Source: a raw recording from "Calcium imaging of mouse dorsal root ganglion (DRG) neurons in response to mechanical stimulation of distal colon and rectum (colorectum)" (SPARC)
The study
Colorectum, spinal nerves and T12 to S1 DRGs were kept together ex vivo in 32–34°C Krebs solution. The collection was made to record sensory neuron responses to colorectal distension, mucosal shear and chemicals, and to map where the neurons lie.

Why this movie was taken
One recording of many, not selected for its content. Live L6 DRG, male mouse, 20 weeks, zymosan group (treatment not detailed). VGLUT2 neurons express GCaMP6f (brighter when calcium rises); widefield. Stimulus, from the file name: mucosal shear (fluid flow along the lining); onset times not recorded. Only a small share of a ganglion's neurons serve the colon. Top: fluorescence as deposited, reduced in size. Bottom: same field, aligned, each spot's rise over baseline relative to its surroundings (white 4%), lightly smoothed in space and time; it hides field-wide changes, and focus shifts, movement or debris can light it up. Rings or crescents during shifts are probably dust. 175 frames, about 35 s (timed from this mouse's other recordings), one in 12 of 2100 kept, so brief events can be missed. Scale unknown.

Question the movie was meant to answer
Do any neurons in this ganglion change calcium during the recording with mucosal shear, and if so which, when and for how long?

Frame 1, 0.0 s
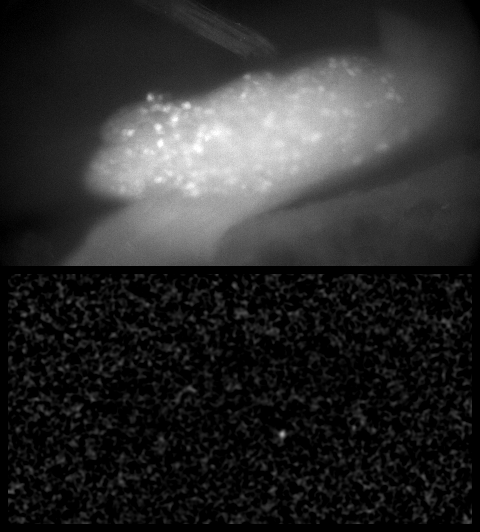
This L6 dorsal root ganglion holds the cell bodies of sensory neurons whose axons split, one branch running to peripheral targets and the other to the spinal cord. Only a few of them serve the colorectum. Fluid shear along the mucosa should open mechanically gated channels in their endings; if spikes then travel up the nerve and invade the soma, voltage-gated calcium channels open and GCaMP6f brightens, typically rising fast and decaying over a second or so. Zymosan is used in other work to sensitise colonic afferents, but one recording without a comparison cannot test that here.

At the start, most visible neurons look to be at rest. Dozens of somata stand out, densest toward one end and along the margins, over diffuse glow from deeper cells and fibres, with paler nerve or root tissue adjoining. Their standing brightness probably reflects differences in GCaMP6f expression, resting calcium and depth, so a bright cell is not necessarily a firing one. The exception is one compact, soma-sized spot near the ganglion's lower flank that is already above its baseline. It may be a neuron active before or at the start of recording, though one frame cannot exclude movement or debris. The faint curved streak elsewhere is not cell-shaped and is probably an artefact. Shear onset is unknown, so nothing can yet be called evoked.

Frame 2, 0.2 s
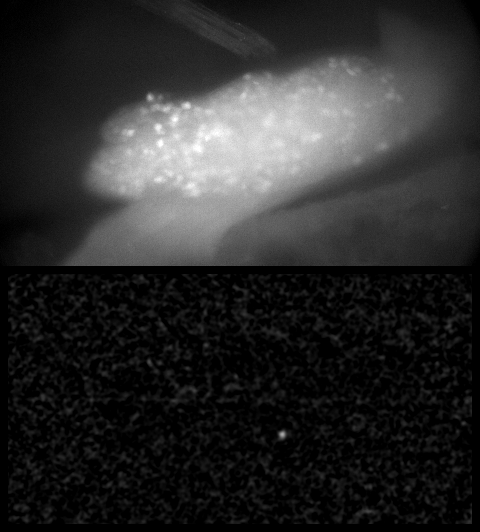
The same single neuron near the lower flank probably still holds raised calcium, while the rest of the ganglion stays quiet. Its soma-sized signal keeps its place at nearly 4% above baseline, as strong as before or very slightly stronger. The curved streak also persists, only a little weaker. It stays a thin arch and never fills in, so its shape, rather than any fading, is what marks it as an artefact. A steady position argues against drifting debris at the neuron, although 0.2 s is short and the temporal smoothing makes neighbouring frames look alike.

If this is a real calcium signal, its persistence fits either continued firing or slow clearance: calcium entering during spikes is pumped out and buffered over hundreds of milliseconds, and GCaMP6f releases it with a further lag. Without a clear fall or a fresh rise, these cannot be separated. No other soma rises convincingly above the background flicker, so there is no sign of a group of neurons being recruited together, and shear cannot yet be named as the cause.

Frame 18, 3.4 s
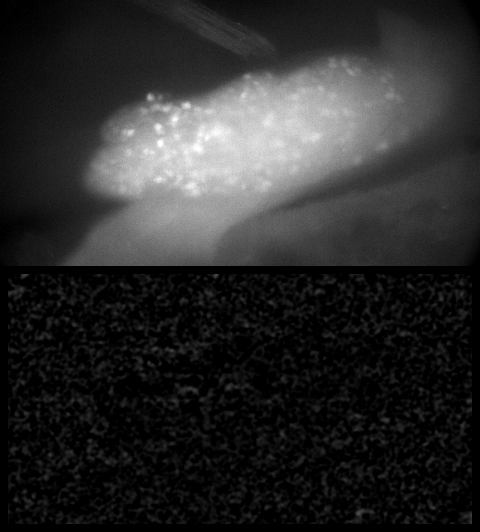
The one active neuron near the lower flank is returning toward rest, its calcium being cleared after firing has slowed or stopped. Its signal stays in place and falls from nearly 4% to about 2% above baseline by 0.8 s, then more slowly to about 1% by 2.4 to 2.8 s. At 3.4 s it is hard to see but still just under 1%, so recovery is not complete. A fixed, soma-sized spot that decays alone, while its neighbours hold steady, makes debris or a focus shift less likely.

A quick first fall with a slower tail is expected as pumps and mitochondria remove calcium and the indicator lets it go. However, GCaMP6f in mouse DRG somata usually returns to baseline within 1 to 2 s of evoked spikes (PMC6513768). A tail beyond 3 s therefore suggests either a large calcium load from a train of spikes or a few further spikes at a falling rate; no separate fresh rise is seen in the sampled frames.

The rise came at or before the start of recording, so its trigger and full duration are unknown: spontaneous activity fits as well as shear. No other soma rises above the flicker, so the other visible neurons look quiet.

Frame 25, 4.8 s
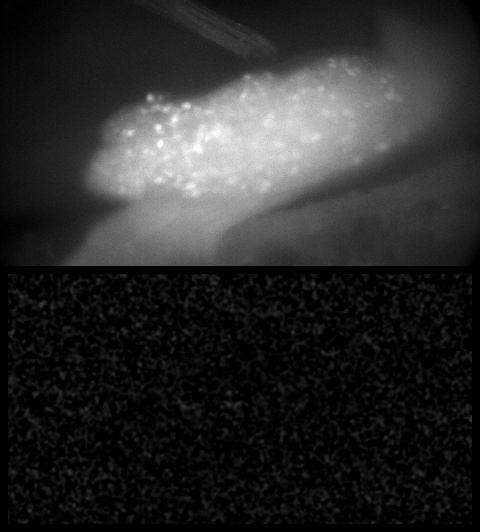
The ganglion stays quiet apart from the lower-flank neuron, which is still finishing its recovery and has not fired again strongly enough to be seen. Too faint now to pick out in single frames, its calcium signal averages about 0.5% above baseline from 3.8 to 4.8 s. This long, smooth tail fits one early bout whose calcium is cleared slowly, perhaps with a few late spikes, rather than steady repetitive firing.

One bright soma on the upper margin keeps a weak extra signal until about 4.6 s and loses it by 4.8 s. The thin arches over the middle of the ganglion, present since the start, disappear at the same moment. A neuron clearing calcium would not keep time with hollow arcs elsewhere, so the tissue has probably shifted slightly.

Either shear has not begun, or it is not driving enough spikes into the visible somata to raise GCaMP6f. Silence in most cells is expected, since colorectal neurons make up less than a tenth even of the L6 ganglion (PMC6513768).

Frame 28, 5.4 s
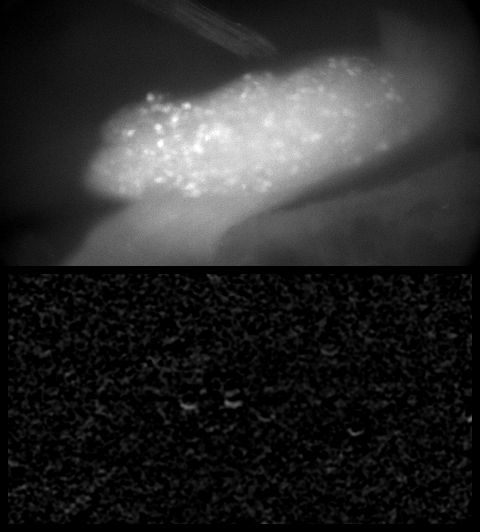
The ganglion as a whole has probably been nudged, and no neuron shows a new calcium rise. Between 4.8 and 5.0 s several thin crescents appear together, all curved the same way, and they persist to 5.4 s. At least one lies beyond the ganglion, where there are no somata. Calcium entering a neuron should fill its soma as a compact spot and then decay, so these arcs are better explained by dust in the light path left out of register once the tissue moved and the image was realigned.

The preparation keeps colon, nerves and ganglion connected, so starting flow across the mucosa could tug on the ganglion. Two other L6 shear recordings, one from this ganglion and one from another mouse, show a similar abrupt shift at about 4 and 6 s. A single bath disturbance or touch would be unlikely to recur at that point, so shear probably begins near here, although no stimulus trace confirms it. If so, the lower-flank neuron's activity came before the flow. That cell is now within about 0.5% of baseline, and the movement brought no visible renewed firing there. Weak responses beside the arcs could be hidden.

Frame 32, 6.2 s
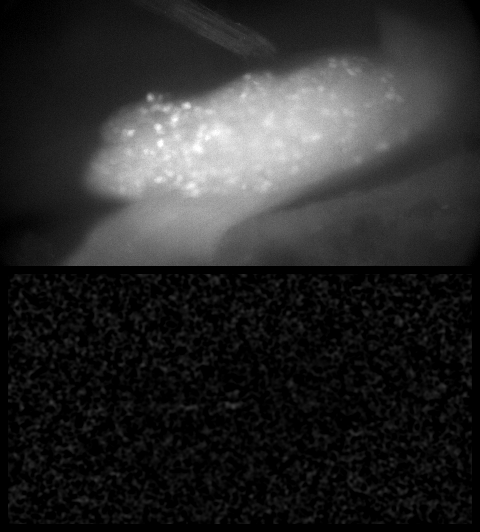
The ganglion is moving back part of the way after its displacement, and its neurons remain quiet. The arcs weaken together from 5.8 s. By 6.2 s most are hard to see, but a mid-ganglion pair remains and the arcs overall are still near half strength. None ever filled in to a soma-sized spot. The arches of the opposite curvature seen before the nudge have not returned, so the tissue seems to be settling at a new, intermediate position. Neurons clearing calcium would be expected to recover at their own rates, so this shared fading supports a tissue shift. Faint texture around the bright somata of the upper margin weakens over the same period, so it was probably cell edges slightly out of register rather than calcium entry.

With the view clearer, no soma is left holding strongly raised calcium. The lower-flank neuron is almost back to baseline, within about 0.5%, with no second bout. A strong, lasting response hidden by the movement is therefore unlikely, though a weak or brief one could have been missed. Whatever moved the ganglion, it did not visibly recruit these neurons.

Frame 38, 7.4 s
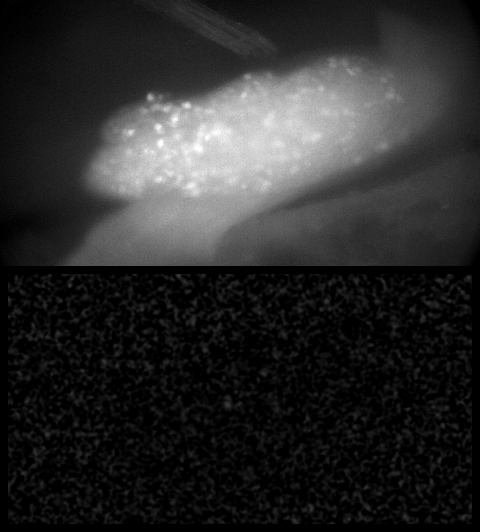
The ganglion stays quiet and nearly settled, with no neuron showing a convincing calcium rise between 6.2 and 7.4 s. The last weak signals are two short, flat streaks over the middle of the ganglion. They linger to about 7.0 s, and their flat, paired shape fits edges still slightly out of register after the shift better than calcium filling a soma.

One of them leaves a faint, more compact smudge at 7.2 to 7.4 s. This could be the start of a weak response in a mid-ganglion neuron, but it barely exceeds the flicker and sits where the residual streak was, so it only counts as a place to watch. A real transient should brighten there as a fixed, soma-sized spot and then decay.

The bright somata keep their standing fluorescence, and the lower-flank neuron shows no second bout. More than a second after the tissue settled, there is still no delayed recruitment that could be tied to shear.

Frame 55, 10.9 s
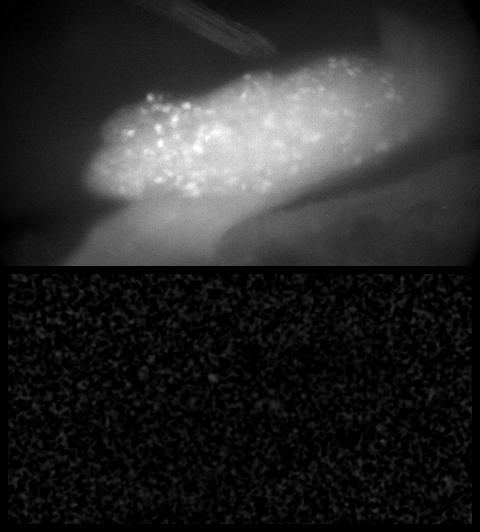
One neuron just inside the upper margin, beside the cluster of bright somata, may be starting a weak calcium rise. A compact, soma-sized spot emerges there at 9.3 to 9.7 s and keeps its place as it climbs over about 2 s to around 1% above baseline at 10.9 s. That persistence sets it apart from the flicker, and no abrupt tissue shift accompanies it. In matched recordings a single spike usually gives more than 3%, with a sharp onset (PMC6513768). So small and gradual a rise would therefore have to be low-rate firing in a weakly reporting cell, or a cell partly blurred by overlying tissue, rather than a strong burst. A fainter signal appears at 10.9 s among the bright somata at the tissue edge, so a slow focus drift remains possible.

The mid-ganglion smudge flagged earlier fades gradually over 8 to 9 s without developing into a transient. It lies where the residual arc was, so it was probably residual misregistration. The lower-flank neuron shows no second bout. The new signal begins more than 4 s after the tissue shift, so even if that shift marks the start of flow, the signal is not clearly time-locked to it.

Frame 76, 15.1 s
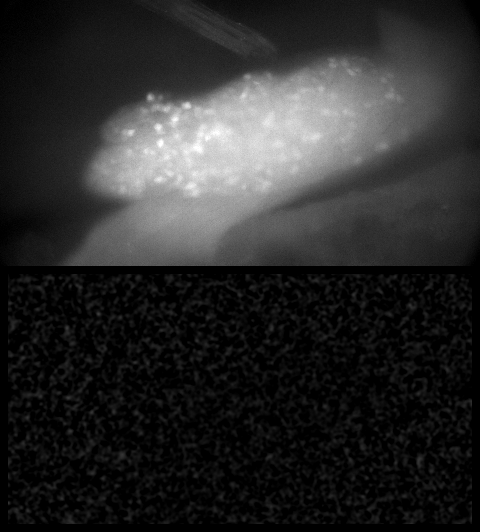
The neuron just inside the upper margin holds its possible calcium rise and then loses it, without developing a strong response. Its spot stays near 1% above baseline through 13.1 s, although flicker hides it in some frames, then declines over 13.7 to 14.3 s and is back at baseline by 14.9 s. The fainter signal among the neighbouring bright somata fades sooner. Apart from the early lower-flank transient, this is the clearest local rise over the ganglion so far. A fixed position for about 5 s favours a small calcium elevation in one cell, perhaps low-rate firing. The slow rise, flat top and slow fall are unlike the sharp onset of a single GCaMP6f transient, and a slow focus drift could produce them, so it stays a candidate only.

By 15.1 s the visible ganglion is quiet, and the lower-flank neuron shows no second bout. If the shift near 5 s marks the start of flow, about 10 s of shear has not produced strong or sustained firing in these somata.

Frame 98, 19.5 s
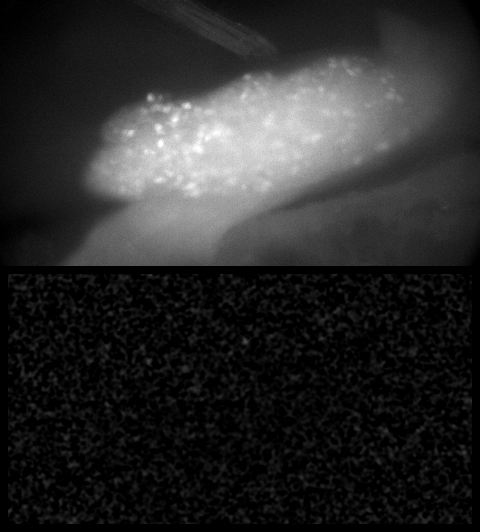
No neuron shows a convincing calcium rise from 15.1 to 19.5 s, so the visible ganglion remains near rest. The most persistent candidate is a bright soma on the upper margin. It shows a faint spot at 15.9 s, then again at 18.1 s and more weakly through 18.7 to 19.5 s, always around 1% or less. By 19.5 s another bright soma farther along the same margin gives a similarly faint signal, and a third nearby is hinted at.

Near-simultaneous weak firing is possible, but high-contrast cells at the tissue edge also brighten when the ganglion shifts or refocuses slightly, and that is the likelier cause. Faint flat streaks across mid-ganglion at 16.5 s suggest such small movements. If these neurons are beginning to respond, they should next rise well above the flicker and decay at their own rates.

The lower-flank neuron shows no second bout, and nothing can be attributed to shear.

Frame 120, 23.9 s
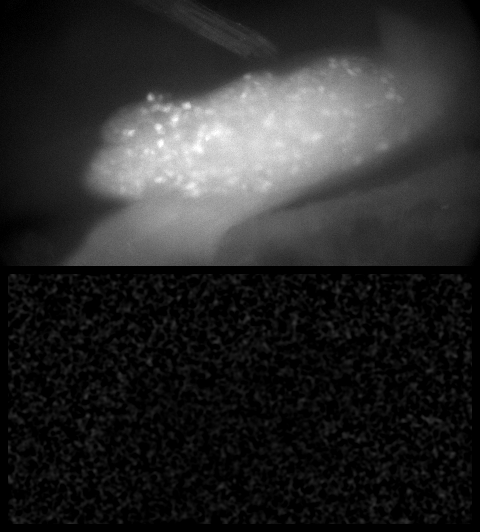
The ganglion's visible neurons stay at rest, with no soma showing a convincing calcium rise between 19.5 and 23.9 s. The bright somata on the upper margin never climb beyond about 1%. The one farthest along that margin is clearest at about 19.9 to 20.3 s, and all of them then sink gradually into the flicker over 20 to 23 s. This slow, overlapping decline, without a peak or a sharp fall in any cell, weakens the case for firing and leaves a slow tissue or focus drift as the likelier cause. The lower-flank neuron also stays at baseline, long after its recovery, so its early activity still looks like one isolated bout.

Lasting shear strong enough to drive colonic afferents hard would probably keep calcium raised in at least a few somata. If the shift near 5 s was flow starting, flow has now run for nearly 20 s. None of the visible somata is then a strong, sustained responder, although deep or weakly reporting cells could still go unseen.

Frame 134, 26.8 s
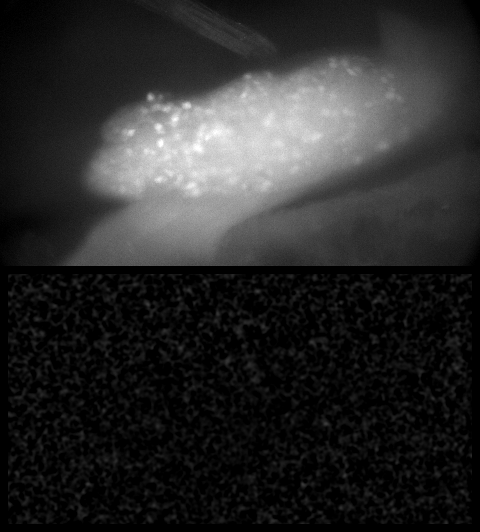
The visible ganglion stays at rest from 23.9 to 26.8 s, with no neuron raising its calcium above the flicker. No fixed, soma-sized spot carries from one sampled frame to the next. The lower-flank neuron and the bright somata of the upper margin all remain at baseline.

The tissue is also steady, without the arcs or streaks that accompanied the earlier shift, so movement is unlikely to be hiding a response. This silence argues against sustained firing in the visible somata. It also argues against isolated spikes of ordinary size there: in matched recordings one spike usually raises GCaMP6f by more than 3% and takes 1 to 2 s to decay (PMC6513768), and a 2 to 3% rise of that kind would stand out from the flicker here. Smaller transients, or cells lying deep or out of focus, could still be missed. Because no stimulus trace exists, silence alone cannot separate neurons that do not respond to flow, including the many that do not serve the colorectum, from neurons not being stimulated.

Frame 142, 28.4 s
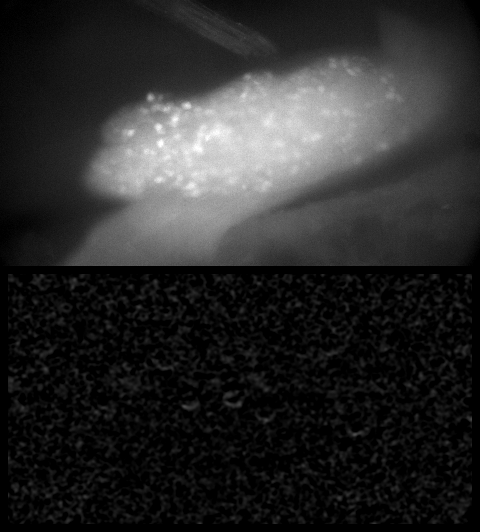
The ganglion has probably been nudged again, and no neuron shows a convincing calcium rise. A faint mid-ganglion spot near 27.8 to 28.0 s reaches only about 1% and is lost at once, so it counts as flicker. Several thin crescents appear together by 28.2 s and sharpen slightly by 28.4 s. They curve the same way and lie across widely separated parts of the ganglion, one near its lower edge. Spiking neurons should brighten as filled somata, so simultaneous hollow arcs fit dust left out of register by a small tissue shift, as around 5 s, better than a recruited group.

This shift comes about 23 s after the first. The two other L6 shear recordings show the same pairing, with a late shift at about 27 and 28 s, so flow stopping or changing in the attached colon is a likely cause, though no stimulus trace confirms it. The lower-flank neuron and the bright upper-margin somata show no rise. Any response to the change should emerge as a fixed, filled spot that outlasts the arcs; a weak one beside them could be masked for now.

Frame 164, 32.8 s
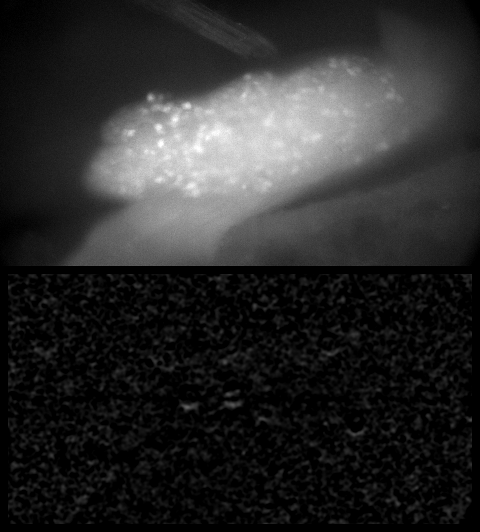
The ganglion stays displaced after the second nudge, and no neuron shows a convincing calcium rise from 28.4 to 32.8 s. The arcs sharpen a little by 29.2 s, then hold their places together for more than 3 s, flattening into short bars by 32.8 s without filling in to somata. Several neurons firing steadily could also keep calcium raised, but they should light up as filled cells and vary independently, so dust left out of register still fits better.

The shift around 5 s partly reversed within about a second and a half, whereas this one lasts. If the first shift was flow starting and the second was flow stopping, the ganglion has simply come to rest in a new position; continued or altered flow would also fit.

The lower-flank neuron and the bright upper-margin somata show no rise. There is therefore no visible burst when the mechanical state changes and none in the seconds after, though weak responses beneath the arcs could be hidden.

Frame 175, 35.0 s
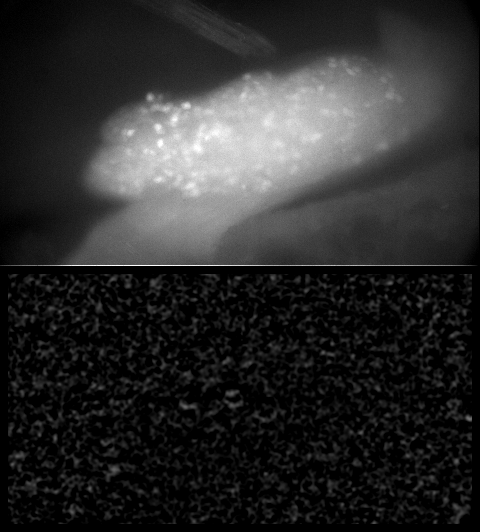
The visible ganglion ends the recording at rest, with no neuron showing a convincing calcium rise from 32.8 to 35.0 s. The arcs keep their places to the end, and the mid-ganglion pair bends into a broken ring with a dark centre, the opposite of a soma filling with calcium. The ganglion stays displaced to the last frame; some arcs look weaker at 35.0 s only because flicker rises everywhere then, including over cell-free bath. A faint filled spot just inside the upper margin strengthens to about 1% after 33 s. That place has crept upward through the whole recording, so slow drift is likelier than firing.

Over the whole recording, only the lower-flank neuron gave a convincing transient, already under way at the start and recovering over about 6 s. It preceded the tissue shift near 5 s that probably marks the start of flow, so spontaneous activity, or a stimulus before the recording, fits better than this shear. One upper-margin cell stayed about 1% up from roughly 9.5 to 14 s and remains only a candidate. The visible somata therefore show no strong, lasting response, while small transients, deep neurons or weak signals beneath the arcs could have been missed.

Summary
This L6 ganglion houses sensory cell bodies, a few of which serve the colorectum. Shear should open mechanically gated channels in mucosal endings; if the resulting spikes invade the soma, calcium enters and GCaMP6f brightens. Over 35 s, almost all visible neurons stayed at rest. One neuron near the lower flank already had raised calcium at 0.0 s, nearly 4% above baseline. It fell to about 2% by 0.8 s and 1% by 2.8 s, was still just under 1% at 3.4 s, and was close to baseline after about 6 s; it did not visibly fire again. A second candidate, just inside the upper margin, was raised about 1% from roughly 9.5 to 14 s; slow focus drift could explain it. The ganglion was probably nudged twice, at about 4.8 s (partly reversed by 6.4 s) and at 28.2 s (lasting to the end), producing crescents best explained by dust. Two other L6 shear recordings show the same pair of shifts, at about 4 to 6 s and 27 to 28 s, so they probably mark flow starting and then stopping or changing. Neither was followed by visible recruitment.

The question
The movie answers this partly. One lower-flank neuron changed calcium convincingly: raised at 0.0 and 0.2 s, decaying through 3.4 s, near baseline by about 6 s. Its onset, and so its full duration, is missing. The upper-margin neuron (about 9.5 to 14 s, shown at 10.9 s) is only a possible weak response. No other visible soma rose clearly; the frame at 26.8 s shows this quiet state with steady tissue. Stimulus onset was not recorded. If the shift near 4.8 s marks flow onset, the lower-flank transient came before it and was not evoked by this shear, and the upper-margin signal fell within the flow period but more than 4 s after its start. Rises of 2 to 3% lasting a second or so in the visible somata should have been seen. Smaller or briefer ones, deep cells and weak signals beneath the crescents (5.4 and 35.0 s) could be missed.

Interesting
1. One neuron fired apparently alone, and its calcium took about 6 s to clear, longer than the 1 to 2 s usual for GCaMP6f in these somata (PMC6513768), so it probably fired a train rather than one spike. A cell at the matching place is active in two other recordings of this ganglion. In another shear run it rises in steps from 26.1 s to about 9% and stays up to the end; in a distension run it rises to about 5% after 31 s. It is therefore probably one repeatedly active neuron, and the different timing in the two shear runs favours intermittent ongoing firing over a response locked to shear. It may still be a colorectal afferent. Time-stamped stimuli, no-stimulus controls and retrograde tracing would decide.

2. The other visible neurons showed little ongoing activity despite the zymosan group label. Any sensitisation here may be confined to few cells, perhaps including the lower-flank one, or appear only with stronger stimuli. Confidence is low from one recording. Matched controls, full-rate imaging and nerve recordings would test it.

3. Somata differed widely and stably in standing fluorescence, with many bright cells toward one end and along the margins, yet the one clearly active cell barely stood out from its surroundings at rest. Standing brightness could reflect neuron subtype, GCaMP6f expression, resting calcium or simply depth, and here it did not predict firing. Optical sectioning, post hoc subtype and GCaMP staining, and a saturating calcium ionophore to measure indicator level would help.

